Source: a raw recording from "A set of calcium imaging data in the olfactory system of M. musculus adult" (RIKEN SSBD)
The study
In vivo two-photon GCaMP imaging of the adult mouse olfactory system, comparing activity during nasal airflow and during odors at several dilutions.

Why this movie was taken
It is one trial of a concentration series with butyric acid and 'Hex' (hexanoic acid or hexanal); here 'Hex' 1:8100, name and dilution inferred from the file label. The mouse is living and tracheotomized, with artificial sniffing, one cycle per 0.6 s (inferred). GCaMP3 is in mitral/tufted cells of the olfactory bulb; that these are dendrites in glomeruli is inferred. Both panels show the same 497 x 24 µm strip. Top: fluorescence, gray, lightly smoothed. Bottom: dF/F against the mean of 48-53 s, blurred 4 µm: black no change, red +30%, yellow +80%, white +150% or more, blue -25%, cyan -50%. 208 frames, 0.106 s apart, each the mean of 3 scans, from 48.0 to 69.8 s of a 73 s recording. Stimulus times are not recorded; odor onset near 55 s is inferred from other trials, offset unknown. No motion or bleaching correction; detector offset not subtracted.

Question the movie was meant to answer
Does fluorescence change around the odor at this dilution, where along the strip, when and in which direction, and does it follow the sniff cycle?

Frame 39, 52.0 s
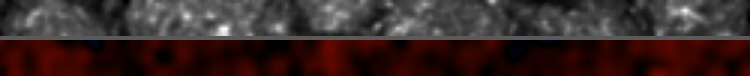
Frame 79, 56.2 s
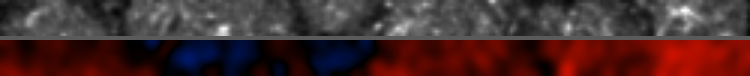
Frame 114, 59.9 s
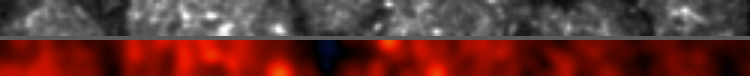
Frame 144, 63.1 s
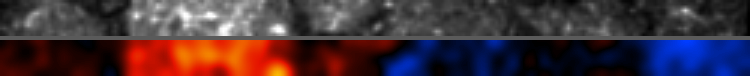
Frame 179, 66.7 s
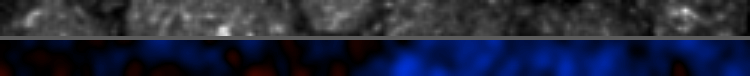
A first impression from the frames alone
Mirror pairing: the two glomeruli lowered at onset are the two that gain when the others lose signal near 62 s. Frames: the large and middle domains are the only ones that drop and stay low from about 55.0-55.2 s. They are also the only ones that step up near 61.9-62.3 s, when the far end falls below its mean and the tufts across the middle lose their gain. The line sample through the large domain shows an abrupt step at about 61.9 s. Inference: this may be an onset-suppressed, offset-excited class of glomerulus. Rebound could come from disinhibition, or from recovery of sensory axons whose firing the odor reduced. The large domain's extra rise from about 59 s, before the switch, complicates a pure rebound account. Odor offset time is unknown.

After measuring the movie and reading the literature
Odor-silenced glomeruli overshoot when the odor response ends
In one mouse's smell center, clusters of nerve-cell branches that dimmed when an odor started were brighter than before about six seconds later in 11 of 12 cases, and which clusters did so partly depended on the odor.

Untestable here and stated first: the files hold no stimulus times, blanks, varied odor durations or sensory-axon signal. That ~61 s is odor end, and every mechanism below, is inference.

Mitral and tufted cell dendrites in this mouse brighten and dim with each 0.6 s artificial sniff. At about 55 s the large (G2) and compact middle (G3) domains lose brightness, -12.3% and -11.3% over two cycles, while the far end gains 23%; their sniff modulation falls by about half. Near 61.8 s both step up by about 28% as the far end falls 48% and G4 37%. The core observation is in the pixels. Lateral shift is at most 0.2 um, and averaging three scans per frame could not create opposite multi-second changes in adjacent domains.

Its exclusivity is overstated. G4 and G5 dip for one cycle, G1 and G5 also rise briefly near 62 s, and G2 has recovered by 57 s and is 32% up before the step. G3 is the clean case.

Across five movies, 12 of 28 glomerulus-trials were strictly suppressed and 11 of the 12 overshot. One of the 11 (G1, butyric 1:900) is barely above threshold. Against a tight link, 7 of the 16 not suppressed were also above baseline then, all with Hex. G2 in Hex 1:2700 misses the strict threshold. Role depends on odor for two glomeruli: G3 is suppressed in 3 of 3 Hex trials and excited in 2 of 2 butyric ones; G4 is the reverse. But the late map is not an inverse of the odor map: column correlations run from -0.64 to +0.16, and only 4 of 14 excited glomerulus-trials are below baseline just after the switch.

Best explanation: odor-evoked suppression of airflow-driven activity, followed by an overshoot at odor end (about 60%). The end of G3's butyric response at 61.3-61.7 s supports an offset there. Levels above baseline are more than recovery. Release from the far end alone is unlikely: in two Hex trials G2 rises first, and in butyric acid the far end collapses by 57 s with no step until 61 s. Odor washout is a serious rival for G2 and G5; it fits G3 poorly, since no Hex dilution excites it.

The nearest opened paper, PMC3578271, reports OFF responses and rebound after odor inhibition in juxtaglomerular neurons; mitral off responses are also known (PMC4219419). What remains is this pattern in mitral/tufted glomeruli under controlled sniffing, with odor-dependent roles for two of them, in one mouse. The source paper could not be read and may plot these trials.

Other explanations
(1) Falling odor concentration after valve closure, exciting glomeruli that are suppressed at higher concentration. For: G2's late-odor level rises with labelled dilution (1:100 +9.6, 1:2700 +22.1, 1:8100 +32.3); G5, excited by Hex, bursts further at ~61 s (+22 to +49). Against: G3 is never excited during Hex at three dilutions (late -6 to +2) yet steps +24 to +31. File order is confounded with dilution. ~25% as main cause; may contribute to G2 and G5. (2) Release from neighbours' lateral inhibition (mechanism within the best explanation). For: G6's fall is within ~0.1 s in the main movie. Against the far end as source: in Hex 1:2700 and 1:100 G2 rises (61.24, 61.20 s) before G6 falls (61.70, 61.66 s), and in butyric acid G6 collapses by ~57 s with no step until ~61 s; G3 could be the source there. Untested. (3) Recovery or rebound of odor-inhibited sensory axons (mechanism). For: sniff-locked modulation falls during the dip. No sensory-axon data here. Untested. (4) Fixed delay after onset, or flow change at ~61 s: needs valve log, blank or varied duration; none available. A pure flow artefact is disfavoured because signs differ by odor (<10%). (5) Motion, bleaching, scaling: <5%; axial motion not measured directly.

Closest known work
NEAREST: PMC3578271 (opened passages): mouse juxtaglomerular neurons with OFF responses that track odor duration, and odor-inhibited neurons of which 4/7 rebound above prestimulus spiking at odor end. Same: suppression then overshoot. Left as new here: it is in mitral/tufted glomerular signal under fixed artificial sniffing, and two glomeruli differ in which odor suppresses them. PMC4219419 (opened passages): mitral cells occasionally show off responses; none in almost 1000 tufted pairs. PMC8059884 (opened passages): suppressive mitral/tufted signals nearly always accompany reduced glutamate, and receptor-level inhibition is one cited cause; no matching overshoot in passages read. PMC8127944 (opened passages): plume imaging of mitral/tufted glomeruli; includes 1 s after odor because inhibition can induce excitatory rebound in tufted cells. PMC11908152 (opened passages): switches between suppression and excitation with concentration, basis for the washout rival. PMC7335155 (opened passages): antagonism and inhibitory responses in sensory axons. Patterson 2013 (PMC3761593): tried, not in the open collection; a lead from memory only.

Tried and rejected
Exclusivity of the pair: rejected. A fixed onset-suppressed class of glomerulus: rejected for G3 and G4, whose sign depends on the odor; G2 tends to dip and overshoot with both odors. Mirror map across the strip: rejected. Correlation of onset with step (rho -0.84) set aside because a step contains the loss of the odor response itself; post-switch level used instead. Suppression as necessary for a late rise: rejected, 7 of 16 non-suppressed are also high. Averaging and excerpting: each frame is the mean of 3 scans, smoothed, gamma-coded; this can blunt sniff peaks and shift times by ~0.1 s but cannot make opposite multi-second changes in adjacent domains. Domain averaging was checked by halving each domain. Times before 48 s are not in the file, so slow earlier drift is unseen. First registration script failed, rerun. G6's lasting drop to about -70% in both butyric trials was not pursued.

